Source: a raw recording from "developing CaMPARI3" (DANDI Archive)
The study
CaMPARI is a fluorescent calcium sensor that violet light converts permanently from green to red while calcium is high. It also dims reversibly when it binds calcium, the opposite sign to GCaMP. To develop CaMPARI3, the authors expressed CaMPARI1 and candidate variants in mice with viral vectors and compared them by two-photon imaging of living visual cortex.

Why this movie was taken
It is one of many such recordings. Mouse phpV15-1 (P60) received CaMPARI1 variant 15 by retro-orbital injection of a PHP.N-capsid virus. Imaging was at 950 nm, 90 µm deep by the recording's name, during visual stimulation of unstored type and timing. Left: fluorescence (darker when calcium rises). Right: same area, fall below each pixel's 85th percentile in this clip, in noise units, 1 (black) to 10 (white); dimming appears white. The clip runs 0-59.6 s, 150 frames 0.4 s apart, each averaging 12 raw frames, with smoothing in time (0.40 s) and space (more on the right). It is a 172x172 px crop of a 512x512 field, enlarged 2-fold; crop and excerpt were placed using the authors' traces, not at random. Scale not recorded. Motion and bleaching are uncorrected; noise mottle, movement, stray light or vessel shadows can also show.

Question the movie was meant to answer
Does the sensor's fluorescence change during visual stimulation, and if so where, when and for how long?

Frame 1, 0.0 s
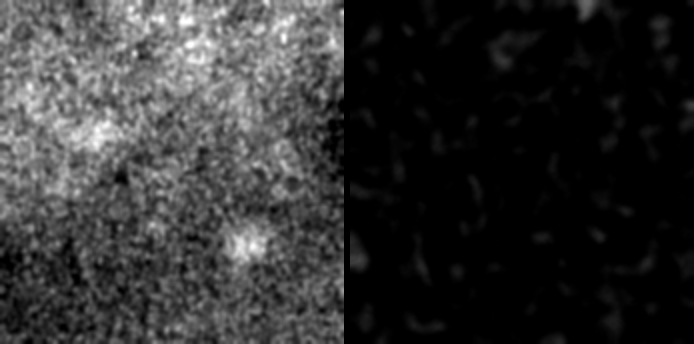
Neurons in the superficial visual cortex of a living mouse are carrying the sensor here, delivered through the blood by a viral capsid. At 90 µm, near the layer 1/2 border in mouse cortex, most of the tissue is probably neuropil (dendrites and axons), with scattered cell bodies. When a visual stimulus drives a neuron to spike, voltage-gated channels admit calcium, as do NMDA receptors at active synapses. In CaMPARI, calcium binds calmodulin, which grips its partner peptide and strains the attached fluorescent protein, so the green form dims until pumps and exchangers clear the calcium. Permanent conversion to red also needs violet light, so the reversible dimming is what could report activity here.

At this moment most of the sensor appears to be in its brighter, calcium-poor state: the dimming map is nearly empty, with only weak scattered flecks and a slightly stronger patch at one edge that noise could explain. Two compact bright patches stand above diffuse neuropil fluorescence and are probably strongly expressing cell bodies, though their brightness reflects expression and focus as well as calcium. Small dark spots may be unlabelled cells, nuclei or vessels. The test is whether cells or neuropil dim together and then recover.

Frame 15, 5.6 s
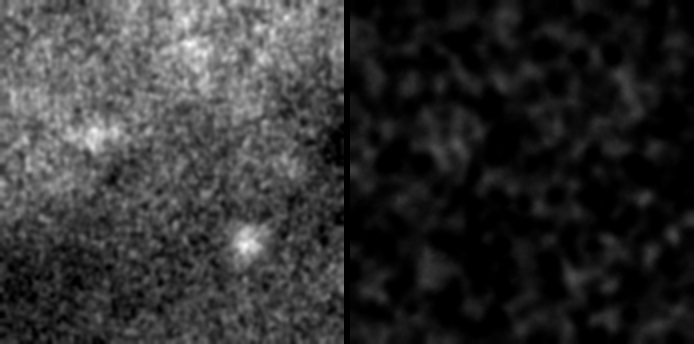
The tissue may be starting a weak, shared calcium rise, though one time point cannot establish it. From 2.0 to 3.6 s the sensor stays close to its bright, calcium-poor state and the dimming map is almost empty. A few flecks return at 4.8 s, and by 5.6 s faint dimming covers most of the field, more widely than the brief scatter at 0.8 s, while the direct image looks slightly darker.

A spread this broad fits neuropil better than a few spiking cell bodies: many dendrites and axons admitting a little calcium together would probably dim the sensor diffusely. The putative cell body in the brighter neuropil has a slightly denser dimming patch over it, but the other bright cell does not stand out. A small focus shift or a dip in light reaching the tissue would also darken everything at once. Dimming that deepens and then recovers would favour calcium. The earlier edge patch has gone, as expected of noise.

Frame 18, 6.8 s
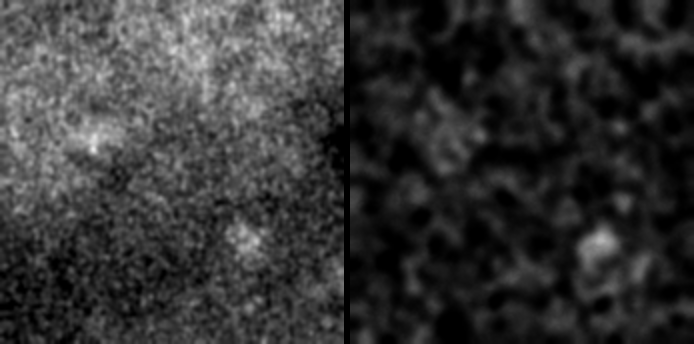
The isolated bright cell, probably a neuron's cell body, now appears to be undergoing its own calcium rise. Its dimming begins at one flank at 6.0 s, spreads across much of the cell by 6.4 s and strengthens again by 6.8 s, while the cell itself loses brightness in the direct image. A burst of spikes opening voltage-gated calcium channels faster than pumps and exchangers can clear the calcium would produce this build-up over about a second; visual drive is possible, but the stimulus time is unknown.

The surrounding tissue also dims a little more, which weakens the idea that the spread at 5.6 s was momentary noise. The other putative cell body and its neighbourhood keep a weaker, persistent dimming patch, so any shared calcium rise is uneven. A focus shift could cost compact bright cells the most light, and that second cell has also changed appearance slightly. Recovery of the first cell without a matching change in the second would favour calcium.

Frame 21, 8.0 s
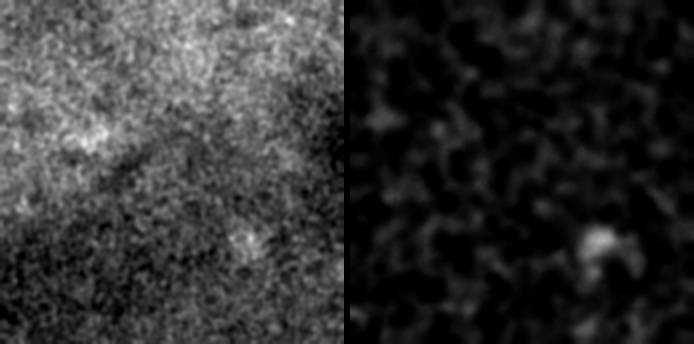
The isolated cell is holding its calcium high while the surrounding tissue returns toward baseline. Its dimming strengthens through 7.2 s, is about as strong at 7.6 s and eases only slightly by 8.0 s, so spikes probably kept calcium entering as fast as pumps and exchangers removed it, although slow calcium release from the sensor could also prolong the signal. The diffuse dimming instead fades to scattered flecks, and the weaker patch beside the other putative cell body lingers to 7.6 s, then mostly disappears.

This separation makes a field-wide loss of light an unlikely explanation for the isolated cell's response, though it could still explain the diffuse dip. A faint arc also remains beside the cell, perhaps a neighbouring process or the cell's displaced edge. The dark streak near the other bright cell, possibly a vessel shadow, has become clearer, so slight tissue movement may contribute. The cell's full recovery is the next test.

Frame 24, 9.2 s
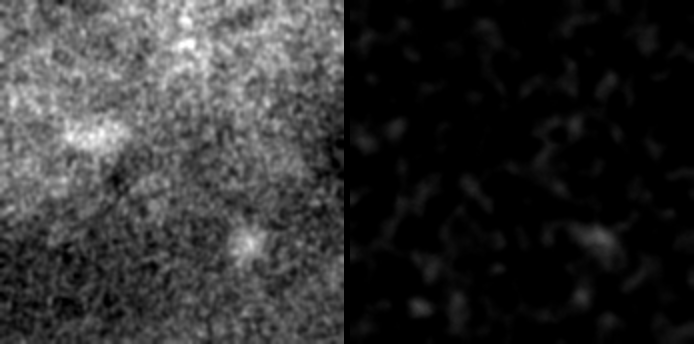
The isolated cell is now clearing its calcium: its dimming weakens at each step from 8.0 s and leaves only a faint patch over the cell by 9.2 s, while the cell regains brightness in the direct image. The rise began near 6.0 s and held from about 7.2 to 8.0 s, so the whole episode lasts a little over 3 s. Probably spiking slowed or stopped, letting pumps and exchangers lower calcium while the sensor released its bound calcium; the decay reflects both steps. The neighbouring arc fades by 8.8 s, so it cannot be assigned to a separate process.

The recovery does not pass the earlier test cleanly. The other putative cell body also brightens and looks broader, small spots appear in the brighter neuropil, and the probable vessel shadow changes shape, so a shift in focus probably adds to the brightening. Calcium still best explains the strong dimming confined to one cell, but the exact recovery time is uncertain.

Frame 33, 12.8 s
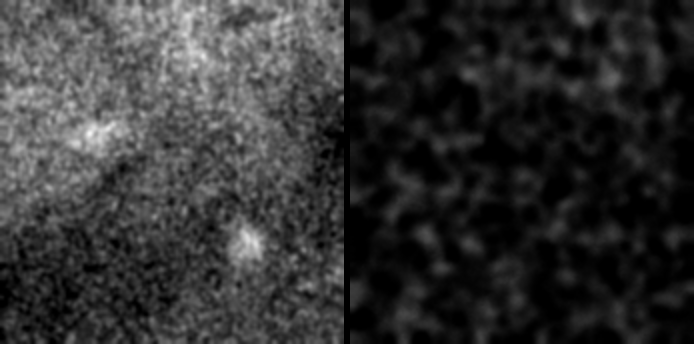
The isolated cell has finished clearing its calcium: its dimming patch is nearly gone at 9.6 s and absent at 10.4 s, and the cell stays bright to 12.0 s. This completes the recovery, and the sensor's return to its bright form shows that the dimming was reversible.

The tissue then enters a second weak, diffuse dimming. It is patchy at 11.2 s, little changed to 12.0 s, and covers most of the field by 12.8 s, with neither bright cell standing out. Shared calcium entry into many dendrites and axons could produce this, as proposed at 5.6 s, and the repeat is compatible with recurring visual or spontaneous drive.

Changing focus is a strong alternative. The small neuropil spots fade by 11.2 s, the other putative cell body narrows into a crescent, and a thin line, perhaps a neurite, is visible from 11.2 to 12.0 s, then is lost. Renewed dimming confined to the isolated cell would favour activity.

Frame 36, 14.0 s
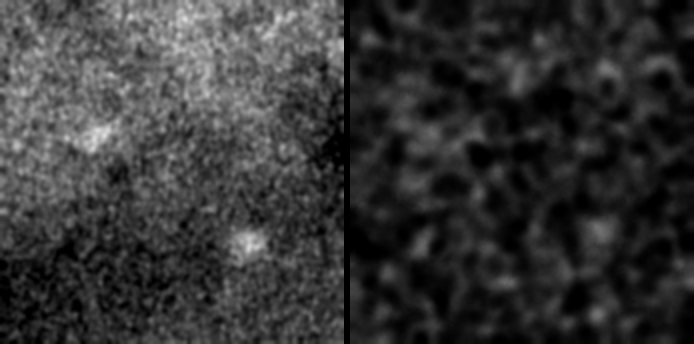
The tissue's second diffuse dimming is deepening, and the isolated cell may be starting another, smaller calcium rise within it. A faint dimming patch appears over the cell's flank at 13.2 s and strengthens through 13.6 and 14.0 s, while that side of the cell fades in the direct image and its bright part flattens. A few spikes could admit this much calcium. The dimming is far weaker than at 6.8 to 8.0 s and does not cover the whole cell, so it is not yet a clear second response.

The neuropil dims too, most obviously around the other putative cell body and in scattered patches elsewhere, as expected if many dendrites and axons share a weak calcium rise. Movement or changing focus could produce the same pattern: that second cell shrinks further, and the dark streak beside it shortens to a compact spot. Dimming that spreads across the isolated cell while its outline holds steady would favour calcium.

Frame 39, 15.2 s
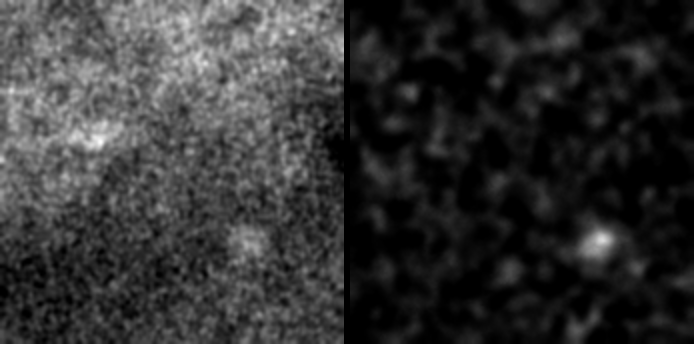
The isolated cell is now in a clear second calcium rise. Its weak flank dimming spreads over the cell by 14.4 s, jumps at 14.8 s and stays strong at 15.2 s, while the cell becomes a faint patch in the direct image without obviously moving. This is no longer the weak, partial event of 14.0 s. Probably a stronger burst of spikes opened voltage-gated channels, so calcium entry outpaced clearance.

The surrounding tissue recovers meanwhile: its diffuse dimming persists to 14.4 s and thins by 15.2 s. The other putative cell body also dims until 14.4 s, more than its surroundings, but then regains about half of its lost brightness by 15.2 s while the isolated cell stays dark. A shared loss of light therefore cannot explain the isolated cell's lasting dimming, though shared input or a change of focus could link the two cells at the start.

The order repeats the first episode, about 8 s later: weak diffuse dimming, then strong dimming in this cell as the tissue recovers. Network input reaching the neuropil before this neuron spikes could produce it, and a repeating visual stimulus might set the interval, but two events cannot establish either.

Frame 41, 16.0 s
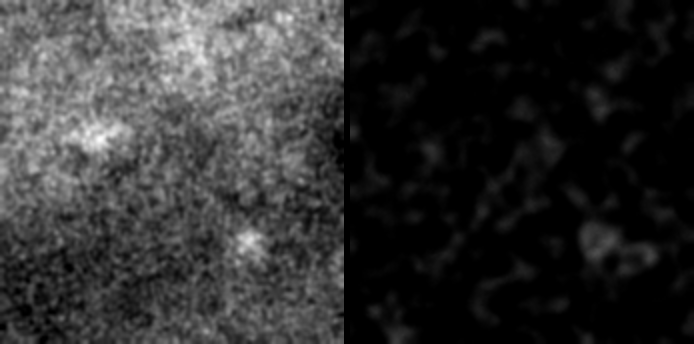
The isolated cell is already clearing calcium from its second rise. Its dimming weakens at 15.6 s and is only a low, broad patch by 16.0 s, when the cell is compact again in the direct image and has regained nearly half of its lost brightness. Spiking has probably slowed or stopped, so pumps and exchangers outpace entry and calcium leaves the sensor. The strong phase seems briefer than the first, perhaps reflecting a shorter burst.

The surrounding neuropil is nearly free of dimming by 16.0 s. The other putative cell body broadens and brightens as much as the isolated cell does between 15.2 and 16.0 s, but it began recovering earlier and now does so mostly in step with its surroundings. Refocusing may therefore add to the brightening of both cells; the delay and the stronger local dimming are what still favour calcium in the isolated cell.

A faint patch beside that cell at 15.6 s becomes a small ring at 16.0 s, recalling the arc at 8.0 s. Its return late in the response makes chance noise less likely. It could be a neighbouring process with slower calcium, but no matching structure is visible in the direct image, and a change of focus recurring at this phase remains possible.

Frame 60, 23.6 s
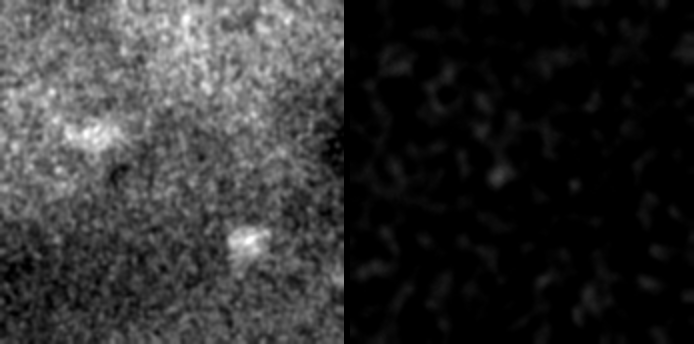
The isolated cell completes its second recovery and then stays in its calcium-poor state. Its dimming patch and the neighbouring ring are gone by 17.2 s, and the cell keeps brightening to about 21.6 s, while the map is almost empty from about 19 s. Probably the neuron fires too little here to load the sensor, with pumps and exchangers holding calcium at rest.

Small diffuse dips cross the tissue near 18.0 s and again near 22.4 s, the second thinning to flecks by 23.6 s. Neither leaves a dimming patch over the isolated cell. After the second, the cell falls back from its brightest state to an ordinary resting brightness by 23.2 s, so a small lagging response or a focus change is possible, but nothing like its first two responses. That weakens the suggestion of a fixed 8 s rhythm: a matching response should still be clearing at 23.6 s. It also suggests that whatever causes the diffuse dip, shared neuropil calcium or a loss of light, need not be followed by a strong response. Stimuli that this neuron prefers only sometimes, or spontaneous firing, could explain the difference.

The other putative cell body is brightest around 19.6 to 21.2 s, along with the tissue as a whole, then fades and flattens as the probable vessel shadow shortens, so changing focus remains likely there.

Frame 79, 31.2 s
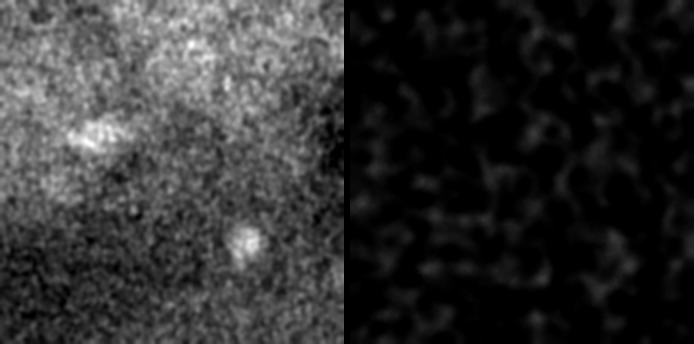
The isolated neuron stays near resting calcium. It shows no clear dimming patch up to 31.2 s, though it has faded slightly with its surroundings since 30.0 s, so about 15 s have passed since its second response without a third of similar strength. Probably it is firing too little to load the sensor, which makes a regular 8 s drive of this cell unlikely.

The tissue keeps making weak, uneven dips: dimming spreads at 24.8 s, nearly vanishes by 27.2 s, returns in patches at 28.8 s, clears at 30.0 s and is scattered again at 31.2 s. Such shallow fluctuations could be ongoing neuropil calcium entry, but light loss, movement or noise would look alike.

The other putative cell body fades at 24.8 s under a denser dimming patch, while the isolated cell keeps its contrast, then regains brightness by 28.8 s. A small calcium rise of its own is possible. The probable vessel shadow beside it lengthens as the cell fades, unlike the shortening seen before, but its changing shape still points to tissue movement.

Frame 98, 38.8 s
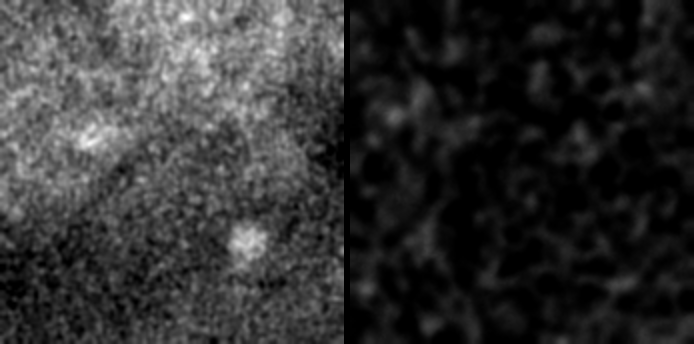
The isolated cell goes through a third calcium rise and recovers. Its dimming begins as a weak patch at one flank by 31.6 s, builds slowly over the cell by 33.6 s and is strongest at 35.2 s, as the cell loses nearly half of its contrast with its surroundings. Probably spiking admits calcium faster than it is cleared, until firing slows: only a trace remains by 36.4 s, and the cell is bright again at 37.6 s.

This rise comes about 20 s after the second, so the neuron responds repeatedly but irregularly, whether to particular stimuli or to spontaneous network drive. The surrounding tissue again dims diffusely at 33.6 s and thins as the cell peaks.

The other putative cell body dims too, losing about a third of its contrast between 32.4 and 35.2 s, and rebrightens by 36.4 s. The two cells therefore dim almost together here, and the isolated cell's dimming is strongest along one edge at its peak, so shared input and movement are both real alternatives to an event in one neuron. Diffuse dimming returns by 38.8 s without a clear patch over the isolated cell, while the probable vessel shadow lengthens, keeping a focus change plausible.

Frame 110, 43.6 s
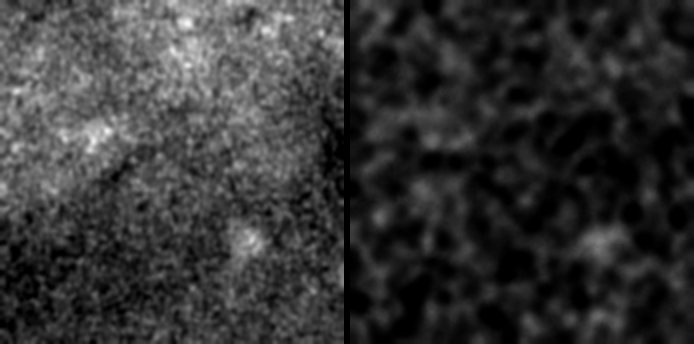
The isolated neuron may be entering a fourth calcium rise, still weak. The tissue's diffuse dimming thins by 39.6 to 40.4 s, while this cell stays bright. A faint dimming patch then appears over it at 42.0 s, changes little at 42.8 s and strengthens by 43.6 s, as the cell shrinks to a small bright part in the direct image. A few spikes could admit this much calcium. The slow start within a field-wide dip resembles 13.2 to 14.0 s, just before the second strong response, but it could still fade.

The surrounding tissue dims broadly by 43.6 s, and the other putative cell body loses brightness under its own patch from 42.0 s. Shared input could raise calcium in both cells and the neuropil. However, small spots in the neuropil sharpen at 42.0 to 42.8 s as both cells change shape, so a focus change could contribute. Strong dimming of the isolated cell as the tissue recovers would favour calcium.

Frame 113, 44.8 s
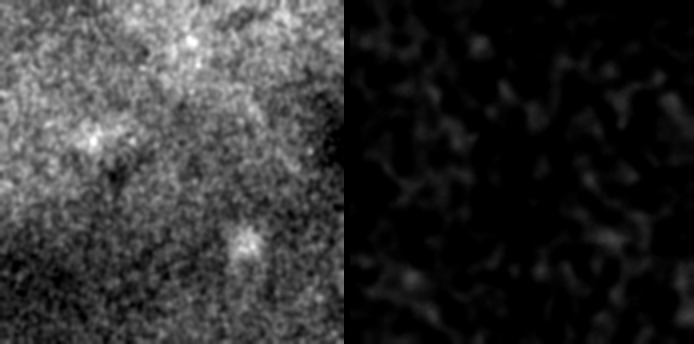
The isolated neuron does not develop a fourth strong calcium rise. Its dimming peaks weakly at 44.0 s, shrinks to a thin band along one edge by 44.4 s and is nearly gone by 44.8 s, with the cell compact and bright again. A few spikes, soon cleared by pumps and exchangers, could do this. But the cell recovers with the surrounding tissue, whereas in its strong responses the dimming intensified or persisted as the tissue cleared, so the test set at 43.6 s is not met.

Movement now looks at least as likely. The other putative cell body's dimming, clearest at 44.0 s, lies along the same side as the isolated cell's, as expected if both shifted together. As both clear, the probable vessel shadow shortens to a spot, while a small neuropil spot and a thin line, perhaps a neurite, sharpen. A weak shared calcium rise remains possible.

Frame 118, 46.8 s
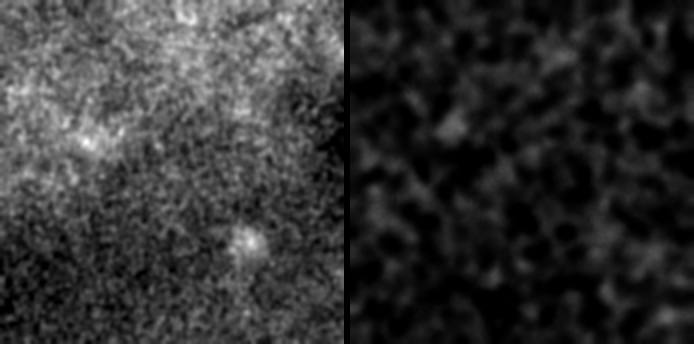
The tissue passes through a calcium-poor state and then begins another weak, shared dip. Dimming is almost absent at 45.2 to 45.6 s, returns as scattered flecks at 46.0 s, and spreads over most of the field by 46.8 s, while the neuropil darkens slightly. Many dendrites and axons admitting a little calcium together could do this within about a second, but so could a loss of collected light.

The isolated neuron stays compact and bright, with at most faint dimming like its surroundings, so it is probably firing too little to load the sensor. Its stronger responses followed dips like this, but other dips passed without one, so a response cannot be predicted.

The other putative cell body broadens at 45.6 to 46.0 s, then narrows as a denser dimming patch forms beside or over its edge at 46.8 s. A small calcium rise is possible, but the probable vessel shadow also fades over this interval, so movement or changing focus remains at least as likely.

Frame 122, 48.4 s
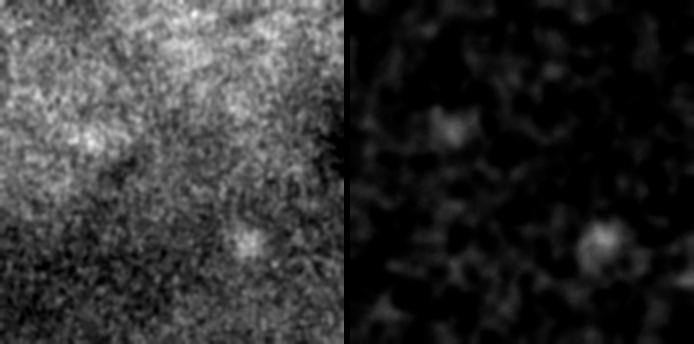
The isolated neuron is probably in another calcium rise, about as deep as its third. Dimming gathers around its flank at 47.2 to 47.6 s, concentrates over the cell by 48.0 s and covers most of it by 48.4 s, when the cell has lost about a third of its contrast and is nearly as faint as at 35.2 s. Meanwhile the diffuse dip, still widespread at 47.6 s, thins to flecks by 48.4 s. This is the separation that was missing at 44.8 s: spiking could keep calcium entering this cell while the neuropil clears, as in its earlier strong responses.

The other putative cell body dims at least as much in proportion, losing over a third of its contrast since 45.6 s, and also outlasts the diffuse dip, so shared input may be raising calcium in both cells. However, both patches are offset toward the same side of their cells, and the probable vessel shadow reappears from 47.6 s, so movement or refocusing probably contributes. Further dimming of the isolated cell, without a matching change in the other, would favour its own spiking.

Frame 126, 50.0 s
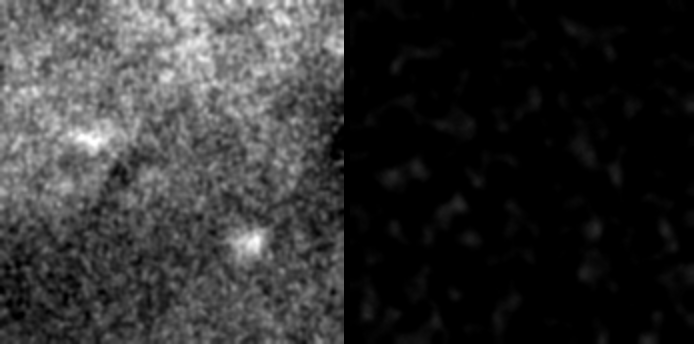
The isolated neuron is clearing calcium after a rise that peaked near 48.4 s. Its dimming is already weaker at 48.8 s, shrinks to a small flank patch by 49.2 s and is almost gone by 50.0 s, while the cell regains brightness steadily. Probably a short burst of spikes ended near 48.4 s, letting pumps and exchangers outpace entry while the sensor released its calcium. The fading takes about 1.6 s, close to the recovery after the third response, so the same clearance and unbinding steps could set the pace; calcium unbinding is known to be slow in CaMPARI1 (PMC6202339).

The other putative cell body's patch fades over the same period as that cell brightens, so the test set at 48.4 s is not met. Shared input to both cells remains possible, but so does refocusing: the probable vessel shadow lengthens and then thickens meanwhile. The neuropil, already clearing, ends nearly free of dimming, with most of its sensor back in the bright, calcium-poor form.

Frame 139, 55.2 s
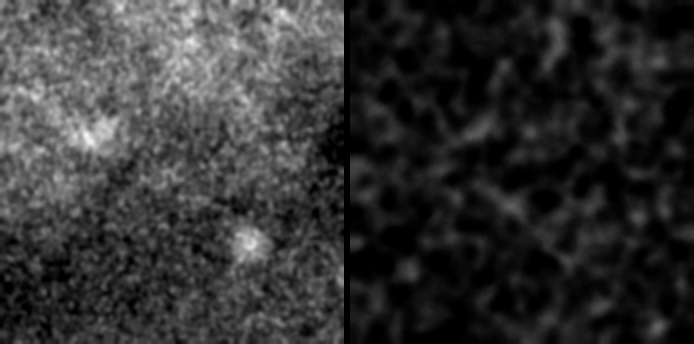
The tissue stays largely calcium-poor, then enters another shared dip that comes on quickly. Weak, patchy dimming at 52.8 s is nearly gone by 53.6 s, and the map is still sparse at 54.4 s. By 55.2 s dimming covers almost the whole field and the neuropil darkens. Many dendrites and axons admitting calcium together could act this fast, but such uniform spread, including over weakly labelled tissue, would also follow a brief loss of collected light.

The isolated neuron stays bright to 54.4 s and fades modestly with its surroundings at 55.2 s, without a dimming patch of its own. It is probably firing too little to load the sensor.

The other putative cell body sharpens to a wedge at 54.4 s, then fades and broadens, with a denser dimming band beside it. A thin line in the neuropil, perhaps a neurite, appears only at 51.6 s, so changing focus remains likely. Dimming that concentrates over the isolated cell as the field clears would favour a response.

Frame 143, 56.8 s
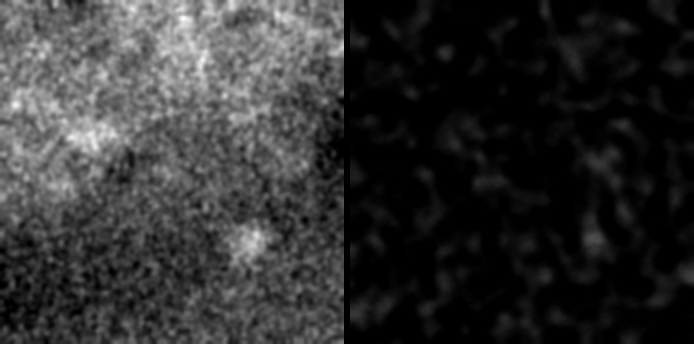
The tissue's shared dip deepens only briefly and then clears. Dimming is strongest at about 55.6 s, thins sharply by 56.4 s and leaves flecks by 56.8 s, as the neuropil brightens. If calcium caused it, entry into many dendrites and axons ended within about a second, letting pumps and exchangers restore the sensor's bright form. As the field clears, a rounded patch and a short band in the neuropil outlast their surroundings, so uniform loss of light cannot be the whole explanation.

The other putative cell body has a denser patch at 55.6 to 56.0 s that lingers to 56.4 s. A small calcium rise is possible, but the cell flattens, neuropil spots sharpen and the probable vessel shadow returns as a compact spot, so refocusing probably contributes.

The isolated neuron does not recover with the tissue. It fades with the dip, losing about a quarter of its contrast between 54.4 and 55.6 s, and is still that faint at 56.8 s, when a weak flank patch stands out as the field clears. This delayed, shallow dimming resembles a small calcium rise from a few spikes, but it is well below the cell's strong responses and slow refocusing could also cause it.

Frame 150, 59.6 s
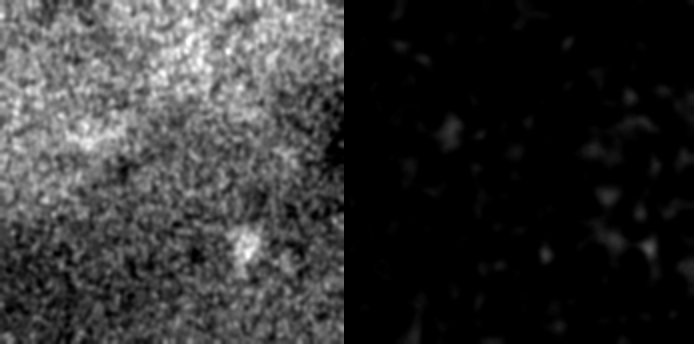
The isolated neuron ends the clip without another strong calcium rise: its faint flank patch weakens at 57.2 s and is gone by 57.6 s, and the cell regains part of its lost brightness. The tissue makes one more weak, patchy dip, broadest near 58.0 s and nearly clear by 59.2 s.

The other putative cell body brightens to 57.6 s, then fades to a crescent as a dimming patch forms over one side from 58.8 s and outlasts the diffuse dip. A small calcium rise is possible, but the probable vessel shadow stretches from a spot into a streak meanwhile, so refocusing is at least as likely. The isolated cell also narrows, with flecks along its edge, as movement would produce.

Overall, the isolated cell dimmed deeply and reversibly four times, near 7, 15, 35 and 48 s, each for a few seconds, probably as spike bursts raised its calcium. The first is the best isolated; in the later ones the other putative cell body dimmed substantially too, so shared input or focus change may contribute. Without stimulus times none can be called visual, and the neuropil dips remain ambiguous.

